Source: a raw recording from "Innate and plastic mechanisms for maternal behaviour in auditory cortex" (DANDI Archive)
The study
Pups away from the nest emit ultrasonic distress calls, and virgin females can learn to retrieve them while co-housed with a mother and litter. The authors imaged calcium in auditory cortex neurons of female mice during tones, pup calls and calls morphed in tempo, to ask how much call sensitivity is innate and how experience and oxytocin shape it.

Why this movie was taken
It is one of many recordings, not chosen for what it shows, and may be uneventful. The virgin female (C57BL/6) was imaged in vivo 24 h after her first retrieval. Earlier, during co-housing, slowed calls were played while her oxytocin neurons were inhibited with halorhodopsin. Calls with changed inter-syllable intervals were played during imaging; sound times are not stored. One grey two-photon panel shows synapsin-driven GCaMP6f in neurons (brighter when calcium rises with firing). Frames are 0.256 s apart, 0-59.14 s, an excerpt of a longer recording (raw frames 145-378 of 810). A 3-frame running mean (0.8 s) and slight smoothing blur fast events; contrast is fixed; motion and bleaching are uncorrected. Scale not recorded.

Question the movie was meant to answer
Do auditory cortex neurons in this female change brightness while tempo-morphed pup calls are played, and if so which cells and when?

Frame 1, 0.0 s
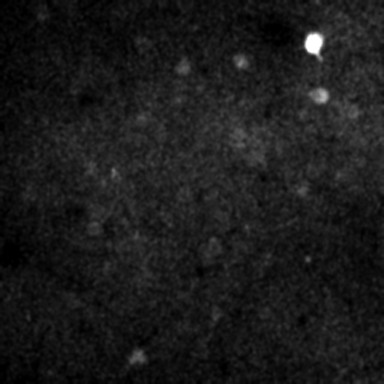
Neurons in the auditory cortex of a virgin female sit in a dense mesh of axons and dendrites (neuropil), here one day after her first pup retrieval. Sound reaches these cells through the thalamus and through neighbouring cortical neurons. When a cell fires, calcium enters through voltage-gated channels and binds GCaMP6f, which brightens within a fraction of a second and fades over several hundred milliseconds. In other cortical work, local inhibition keeps such responses sparse and oxytocin can loosen that inhibition. The experiment asks which cells respond to calls of altered syllable spacing, after slowed calls were paired with silenced oxytocin neurons.

Most of the population looks quiet now: only a handful of cell bodies stand out above dim neuropil, and a few are faint rings, as expected when the sensor is kept out of the nucleus. One neuron saturates the display, its soma evenly filled and a short process, probably a proximal dendrite, leaving it. It could be firing strongly, or it could be an overexpressing or unhealthy cell with chronically high calcium; a single frame cannot separate these. The moderately bright neighbour beside it raises the same question. Dark gaps in the neuropil are probably blood vessels.

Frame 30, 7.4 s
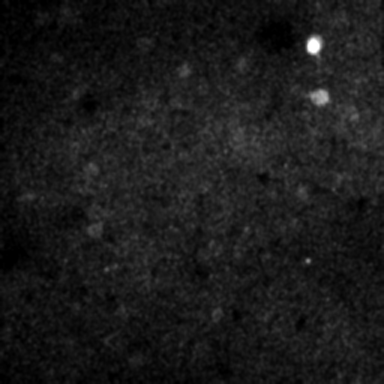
Calcium rises briefly in at least two neurons while it falls in several others, each with its own time course, so activity here is sparse and not shared across the population. A soma below the bright pair, near the right edge and barely visible at the start, lights up by 1.3 s, dims by 3.6 s and is nearly lost in the neuropil by 6 s. A soma near the upper edge glows at about 0.5 s, disappears by 2 s and returns at 5.6 s, while the soma close beside it holds steady. Both fit short bursts of spikes followed by calcium extrusion and GCaMP6f unbinding. A call could have driven them, but without sound times spontaneous firing is equally possible. A single punctum in the left half also flashes at 2.6 s, perhaps an active bouton.

The soma to the left of the brightest cell loses about half its glow within 3 s, and one at the far lower edge of the field fades by 6 s, probably after earlier activity. The brightest neuron's saturated area shrinks and its process dims, which suggests falling calcium, though slight focus drift could contribute: the dark gap beside it has widened. Its neighbour stays fairly bright, more consistent with high baseline fluorescence or sustained firing than with a discrete response.

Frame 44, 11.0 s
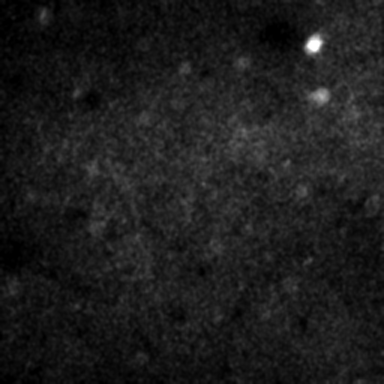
Two neurons in the left half of the field raise calcium almost together, while most others do not. The soma near the upper edge, which had already flared at 5.6 s, and the one left of centre are both faint at 7.4 s, clearest near 8.2 s and fading by 9.2 s. The fast rise and slower decay fit brief spiking, perhaps from shared thalamic or cortical input. A common call is possible, but one near-coincidence without sound times cannot show it. A third soma, in the upper left corner, emerges only by 9.7 s, peaks near 10.2 s and stays visible, so recruitment remains sparse and staggered.

The brightest neuron recovers by about a third between 8.4 and 9.5 s while its neighbour and the tissue hold steady, which probably is renewed firing. By 11.0 s its process is gone, its neighbour is dimmer and blurred, a small bright punctum smears and a thin curved neurite appears beside the neighbour. That combination indicates brain movement through the focal plane, so these late dimmings should not be read as falling calcium.

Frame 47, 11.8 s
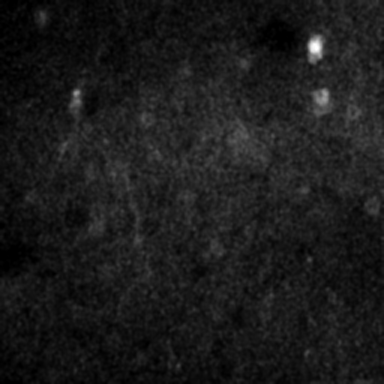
The small cell beside the left dark gap probably fires as the tissue moves again through the imaging plane. It brightens about fourfold between 11.0 and 11.5 s, while a faint soma that otherwise stays steady only doubles and the brightest neuron does not gain, so refocusing alone is a less likely explanation. A thin neurite running down from it lights up over the same frames, perhaps its own dendrite.

Other changes here fit a shift in depth better. Thin neurites elsewhere in the left half, probably dendrites or axons, come into view by 11.3 s, a faint ring-shaped soma emerges at the right edge, and the brightest neuron's process reappears at the same time. The rings are probably quiet, nucleus-excluded somata entering the plane, although activity cannot be excluded. By 11.8 s the brightest neuron, its neighbour and the small cell all gain a dimmer lower copy. That is a sudden sideways displacement blended by the running mean, not a change in cell shape. The animal probably moved; whether a call prompted it cannot be told.

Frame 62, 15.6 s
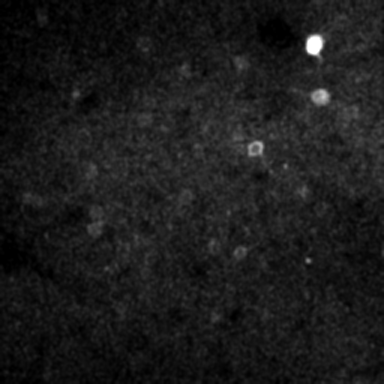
Two neighbouring neurons near the middle of the right half raise calcium one after the other, and these are among the clearest responses so far. The tissue has settled: by 13.1 s the brightest neuron, its process and the small punctum are sharp again, so that cell's recovery is mostly refocusing.

The first soma is bright at 13.8–14.1 s and nearly gone by 14.8 s, as expected after brief spiking as calcium is cleared. The second, just below and to its right, is undetectable at 14.8 s but a crisp ring at 15.6 s. The steady bright pair argues against a shift in focus, and the dark nucleus suggests healthy sensor expression. A fainter ring also appears lower in the field. Successive firing could reflect different timing preferences within a call, local connections or chance; without sound times these cannot be separated.

The small cell beside the left dark gap stays well above its starting brightness once the tissue is steady and then fades gradually over about three seconds. That fits calcium decay after its burst better than refocusing, and the slow fall suggests spiking that tapered off.

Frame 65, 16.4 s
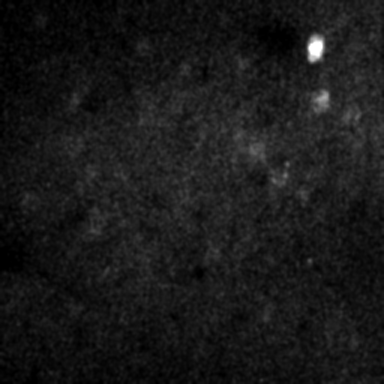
The brain is moving through the imaging plane again, so the fading of the ring-shaped neuron cannot be read as calcium clearance alone. That neuron is still crisp at 15.9 s, dims by 16.1 s and is a blurred patch by 16.4 s. Over the same frames the brightest neuron loses its process and stretches downward, its neighbour becomes dim and lopsided, and the small punctum and the faint ring lower in the field weaken. So many unrelated structures changing together fits tissue displacement better than shared inhibition. The ring's dark nucleus also fills in, as expected if the plane slides from the soma's middle toward its cap, though decay after spiking may contribute. Its earlier rise, before this movement, still looks like a real response.

A broken ring with beaded edges appears just below and to its right by 15.9 s and persists. It is probably a soma rim or neurites entering the plane; a calcium rise cannot be excluded. The animal probably moved, whether or not a call played.

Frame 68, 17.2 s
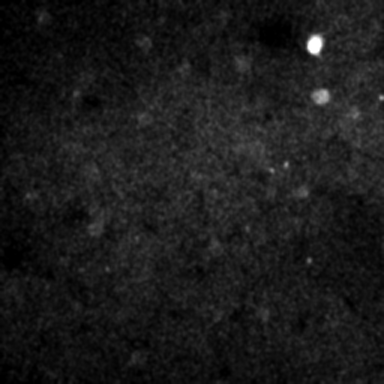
The cortex is settling again after the movement, and no neuron shows a calcium rise that can be separated from refocusing. By 16.6 s the brightest neuron is compact with a short stub of process, and by 16.9 s its neighbour is round again. Several faint somata across the left half and upper edge sharpen over the same frames, which fits their return to focus better than a shared response to a call.

The ring-shaped neuron does not come back: it spreads into haze by 16.9 s and is almost lost in the neuropil at 17.2 s. Calcium clearance after its earlier spiking now seems a more likely contributor, but the plane has probably not returned to its earlier depth. The broken ring below it has lost its arc, leaving two small puncta, and another punctum has appeared at the right edge. These are probably neurites crossing the plane or axonal swellings, so the broken ring was probably not a responding cell.

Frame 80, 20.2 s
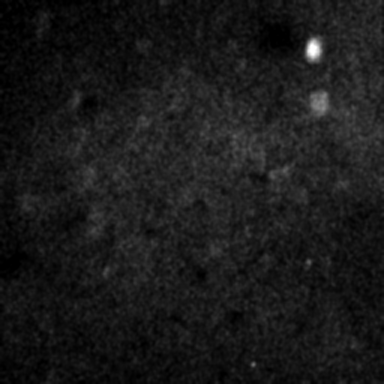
Calcium probably rises slowly in a few faint neurons while the tissue is fairly steady, between about 17 and 19.5 s. The upper-left soma roughly triples to a peak near 17.9 s, a soma at the far lower edge brightens over the same second, and the small cell beside the left dark gap rises again near 18.9 s. The bright pair shows no matching gain, which favours firing over refocusing, but the rises are small and follow a recent displacement. The brightest neuron meanwhile loses about a fifth of its glow, so its calcium may be falling.

The two puncta below the former ring-shaped neuron join into a V by 18.2 s, separate again at 19.2 s and rejoin at 19.7 s. They are probably two arms of one curved or branching neurite cut at slightly different depths, although a soma rim remains possible. This favours structure over activity for the earlier broken ring. Several small puncta in the left half at 17.7 s mostly fade by 18.7 s, as brief calcium in axonal boutons might. The ring-shaped neuron shows no renewed firing.

By 20.2 s the brightest neuron and its neighbour dim, shift and stretch in the same direction, which indicates renewed tissue displacement.

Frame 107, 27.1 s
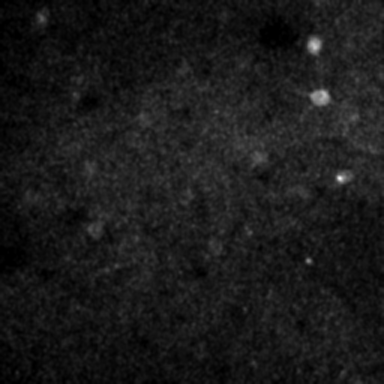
Calcium probably rises in a few scattered neurons, one after another, while most of the population stays quiet. A ring-shaped soma near the centre appears at 24.8 s and fades by 26.1 s. By then another soma brightens in the right half, just below where the ring-shaped neuron fired at 15.6 s. It lies too low to be that cell or the first responder of 13.8 s, so a third neighbour is probably active. It dims by 27.1 s as the right-edge soma that fired at 1.3 s flares again and the upper-left soma re-emerges, these two rising together. The order elsewhere is staggered, which suggests brief, separate spiking rather than one shared response, but movement around 26 s blurs the bright pair. The right-edge flare is strongest at one side of the soma, perhaps a dendrite base or overlapping neurite, with the dimmer soma brightening alongside.

The brightest neuron continues to dim, losing about half its glow since 20.2 s, while its neighbour stays bright and sharpens, showing a darker nucleus and a side process. Slow depth drift could contribute, but one cell fading beside a steady partner also fits a gradual fall in firing. The neighbour's nucleus excludes some sensor, so my early concern about its health is weaker.

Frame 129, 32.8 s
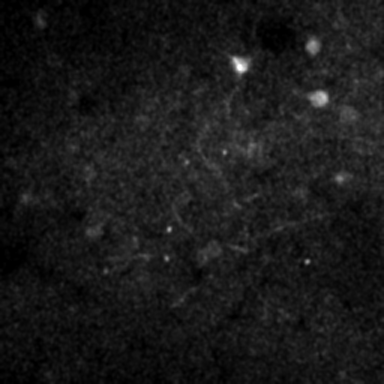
The neuron just below the dark gap near the bright pair, dim since its glow at the start of the movie, fires strongly, the clearest response so far. It is invisible at 28.9 s, but by 30.0 s its soma and dendrites glow; it dims slightly by 31.0 s, then doubles in a second, larger bout that starts near 31.5 s and peaks at about 32.3 s. The bright pair stays in place and in focus through most of this, which favours calcium entry over displacement. Its tapered soma and long process suggest a pyramidal cell, with back-propagating spikes probably carrying calcium into its dendrites. Two bouts fit repeated input, perhaps successive syllables or calls, but spontaneous bursting fits too.

The ring-shaped neuron of 15.6 s also fires again, rising together with this cell from 29.2 s and peaking at 29.7 s; a fainter ring beside it and another near the lower edge appear briefly, so a few cells may share a drive. The right-edge soma stays bright with two peaks, near 28.7 and 30.2 s, before declining, so its response was sustained rather than brief.

By 32.8 s the long process fades despite the bright soma, while other neurites and puncta emerge below; a depth shift probably contributes, though activity in separate axons or dendrites is possible.

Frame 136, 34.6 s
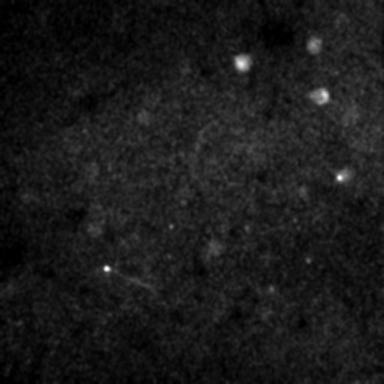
The strongly firing neuron below the dark gap still holds high calcium, so its second bout outlasts a single brief burst; it gains slightly to about 33.8 s, and its bright core then shrinks as clearance overtakes entry. Its loss of dendrites and rounder outline more likely reflect the plane sliding off the dendrite bases. The neurites and puncta elsewhere fade together by 33.8 s, and the bright pair's lower cell then shows a clearer dark nucleus, both as expected from a depth shift.

Two distant compartments brighten together from about 34 s: the right-edge cell, dimmest near 33.5 s, and a punctum in the lower left with a thin neurite leading from it. The right-edge spot flares where it did before and its dimmer soma brightens with it, so calcium entry into that cell is plausible and a merely crossing neurite is less likely. The lower-left punctum was faintly present at 32.8 s, but its neurite was not, so refocusing probably contributes. Shared call drive remains unproven.

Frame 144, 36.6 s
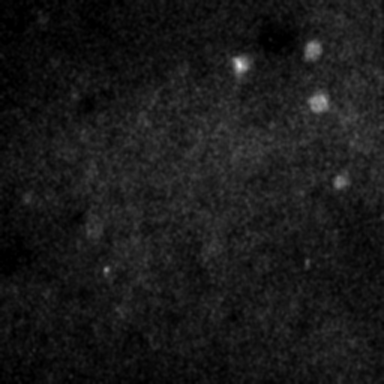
The neuron below the dark gap probably fires again on top of calcium that had not fully cleared. Its soma brightens by about half from 35.1 s and is brightest at about 35.8–36.4 s. The pair's upper cell rises modestly over the same frames and falls back, while the lower cell changes little, so part of this rise may be refocusing. The neuron's long process, probably a dendrite, returns too, but the segment away from the soma appears first. That order fits a tilted process entering the imaging plane better than a spike spreading outward, which again points to some refocusing.

Other structures support a depth change: fine neurites appear beside the pair's lower cell at 35.6 s, and that cell's dark nucleus then fills in as its outline rounds. The right-edge cell and the lower-left punctum fade smoothly together over about two seconds. That could be calcium clearance after their shared rise or the same slide in depth, and the movie cannot separate these. By 36.6 s the pair has shifted and the firing neuron has dimmed, stretched and lost its process, so this last drop is mostly tissue movement rather than calcium clearance.

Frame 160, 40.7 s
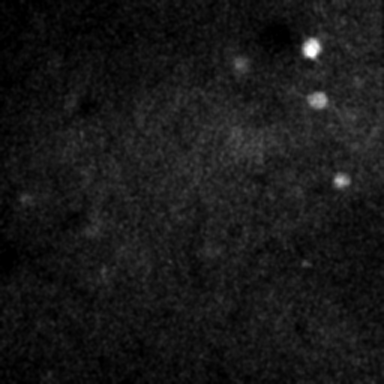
Calcium now rises sharply in the pair's upper cell, the brightest neuron early in the movie, while it falls in the neuron below the dark gap. The upper cell first nearly doubles between 36.4 and 37.6 s as the tissue resettles, holds or sags slightly to 39.4 s, then doubles again to saturate its core and peak at 40.2–40.4 s. The first step may be partly refocusing, since its lower partner also brightens then. During the second the partner barely changes, so renewed spiking is the better explanation. This cell can therefore change its firing, which weakens my early suspicion of chronically high calcium.

The neuron below the gap dims steadily from 37.4 to 40.2 s, losing over a third of its glow while the tissue is quiet, so calcium clearance contributed more than I allowed at 36.6 s. A fall over several seconds is slow for GCaMP6f and suggests dwindling firing. Its steeper drop at 40.7 s comes with tissue movement.

The right-edge cell flares again, peaking near 38.7 s while the pair is steady; its bright spot and its rounded soma brighten together, so the whole cell probably takes up calcium. Fine neurites in the middle at 37.4–37.9 s could be active axons or a depth shift.

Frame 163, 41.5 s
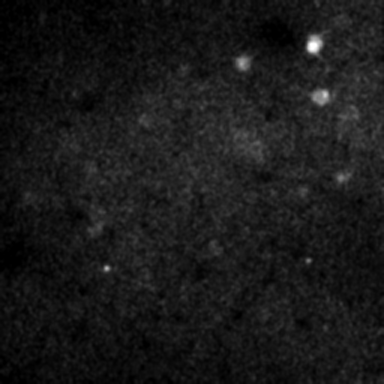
Movement through the imaging plane dominates this interval, and no somatic calcium rise can be separated from it. As the tissue shifts, the pair's upper cell elongates at 41.2 s, then regains its thin process by 41.5 s, while its partner first dims and then shows a bright spot at one side of its soma. That spot is probably a dendrite base or overlapping neurite coming into the plane. The upper cell loses only about a sixth of its brightness and its core is still saturated, so its calcium probably remains high after the recent spiking.

The neuron below the dark gap brightens by 41.5 s only to its level just before the shift. Its abrupt drop at 40.7 s was therefore mostly displacement, while the slower decline before it still fits calcium clearance. The lower-left punctum, absent at 41.0 s, is bright by 41.5 s, at the same site as its flash at 34.6 s. Calcium entry into a bouton is plausible, though a steep neurite re-entering the plane would look similar.

The right-edge cell loses more than half its glow after 40.7 s, shrinking from a rounded body to a small core with a side arm. Depth change probably contributes, alongside possible calcium clearance.

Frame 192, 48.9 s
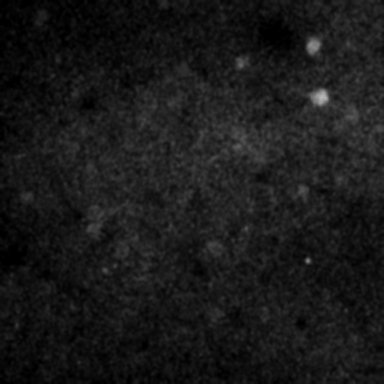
Calcium probably falls in three neurons as their firing dwindles, while a fourth holds steady. The pair's upper cell is no longer saturated by 42.2 s and loses more than half its brightness by 48.9 s. The neuron below the dark gap holds until about 44 s, drops as the tissue shifts and ends as a patchy remnant, and the right-edge cell is nearly gone by 46.3 s after a small return at 44.5 s. The pair's lower cell stays bright and ends as the brighter of the two, so bleaching or a general loss of signal is unlikely. GCaMP6f fades faster than this after a single burst, so spiking probably tapered off rather than stopped at once. The upper cell also loses its process, so depth drift may contribute.

The lower-left punctum peaks near 42.0 s and fades by about 43 s, as a brief bouton response would. The upper-left soma brightens at 42.8 s and then fades, possibly from brief spiking, without the right-edge cell. Puncta beside the lower cell and near the centre appear around 44.0 s, just before the tissue shifts at 44.8 s, so they are probably neurites crossing the plane, although bouton activity is possible. No shared response to a call is evident.

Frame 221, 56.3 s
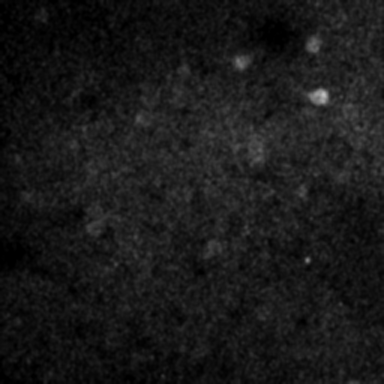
A neuron right of centre fires the sharpest burst of the movie. Its soma is lost in the neuropil at 52.7 s, is brilliant at 53.8 s, has dimmed at 55.0 s and is a faint patch by 56.3 s. The bright pair stays recognisable throughout, so fast calcium entry and then clearance explain this better than refocusing. It sits exactly where the ring-shaped neuron fired at 15.6 and 29.7 s, so it is almost certainly the same cell firing a third time. The dark nucleus visible as it dims suggests healthy sensor expression.

The neuron below the dark gap brightens slightly near 52 s and then rises with this cell from 53.2 s, with a thin process, probably a dendrite, below it. These two also rose together near 29.5 s, so they may share input, perhaps from a call, but two coincidences cannot show that.

Earlier, near 50.5 s, three widely separated structures brighten together and fade within about two seconds: the upper-left soma, the right-edge cell and a brilliant punctum near the centre, probably an active bouton or dendrite. The pair does not brighten with them, so shared drive is more likely than refocusing. The pair's upper cell keeps dimming and shows a darker centre while its partner stays bright; falling calcium is likely, and my early worry about its health weakens further.

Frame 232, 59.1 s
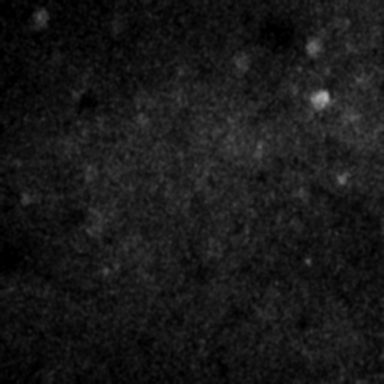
Calcium rises almost together in two widely separated neurons, at the upper left and right edge, while the neuron below the dark gap loses calcium. Both brighten from about 57.3 s. The right-edge cell peaks near 57.9–58.1 s and then dims, while the upper-left soma stays visible to 59.1 s. The pair's lower cell changes little at the onset, which favours brief spiking over refocusing. These two also rose together near 27 and 50.5 s, so they may share an input. The coupling is loose, because the upper-left soma rose without the right-edge cell near 10, 18 and 43 s, and the right-edge cell flared alone near 38.7 s. A dim rounded body surrounds the spot's bright core and has brightened with it at each flare, so the soma takes part and a merely crossing neurite is less likely.

The neuron below the gap fades gradually, so its resumed firing has probably ended. The lower cell's long thin process, probably a dendrite, appears only around 57.3 s without a matching somatic rise, suggesting a depth shift. Displacement at 59.1 s makes the last dimming less certain. Sparse, mostly staggered activity is clear across the movie, but call or tempo responses cannot be assigned.

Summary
Auditory cortex neurons receive sound through the thalamus and local circuits. Spiking admits calcium, which brightens GCaMP6f. In this female, one day after her first retrieval, activity was sparse and mostly staggered over dim neuropil. Two left-half cells rose together at 8.2 s. Two neighbouring cells right of centre rose in turn at 13.8–14.1 and 15.6 s, and the second, ring-shaped one fired again at 29.7 s and, most sharply, at 53.8 s. The neuron below the dark gap glowed at the start, faded within seconds, fired strongly from 29.4 s with a larger bout at 32.3 s, probably again near 36 s, and resumed near 53.5 s. The pair's upper cell dimmed smoothly from about 14 to 35 s, rose in two steps near 37 and 40 s and dimmed again by 59.1 s, while its partner changed much less. The upper-left and right-edge cells rose together near 27, 50.5 and 57.5 s. Brief tissue shifts near 12, 16, 20, 26, 37, 41 and 45 s make brightness changes at those moments unreliable.

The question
The movie answers this partly. Individual neurons do change brightness, and several changes cannot easily be explained by movement: the two cells at 13.8–15.6 s, the neuron below the dark gap at 30.0–32.3 s, the pair's upper cell at 39.7–40.4 s, the joint rise of three separate structures at 50.5 s and the burst at 53.8 s. In each case the neighbouring bright cells stayed comparatively stable. Changes near 11.8, 16.4 and 41.2 s are mostly displacement, although the small cell beside the left dark gap probably fired at 11.5 s. Whether any response was driven by calls, or tuned to their tempo, is not answered, because sound times are missing. The movie also cannot show an effect of retrieval experience or oxytocin silencing, since it has no comparison animal or earlier session.

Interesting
1. The pair's upper cell fades over about 20 s, with a time constant near 13 s, then doubles within a second at 40 s, while its partner stays steadier. Isolated bursts elsewhere faded with time constants of about 0.4–1 s, so this could be prolonged, tapering firing or a slow excitability change. Confidence is moderate to low, because slow depth drift could also contribute. A calcium-independent second fluorophore and volumetric imaging would separate these.

2. Some distant cells rise together repeatedly: the upper-left soma with the right-edge cell near 27, 50.5 and 57.5 s, and the ring-shaped neuron with the neuron below the dark gap near 29.5 and 53.4 s. Each also fires without its partner, so the coupling is loose. Shared call input is possible. Confidence is low, with few events. Motion-corrected traces from all 810 frames, aligned to sound times and compared with silence, would test it.

3. Tissue shifts recur roughly every 4 s in this recording, but no such rhythm was found in two others from the same mouse. Sounds can evoke small body movements in mice (PMC9905016), so the shifts might follow the stimuli. Confidence is low, because the rhythm only borders on what chance could give. Sound times and a video of the animal would test it.

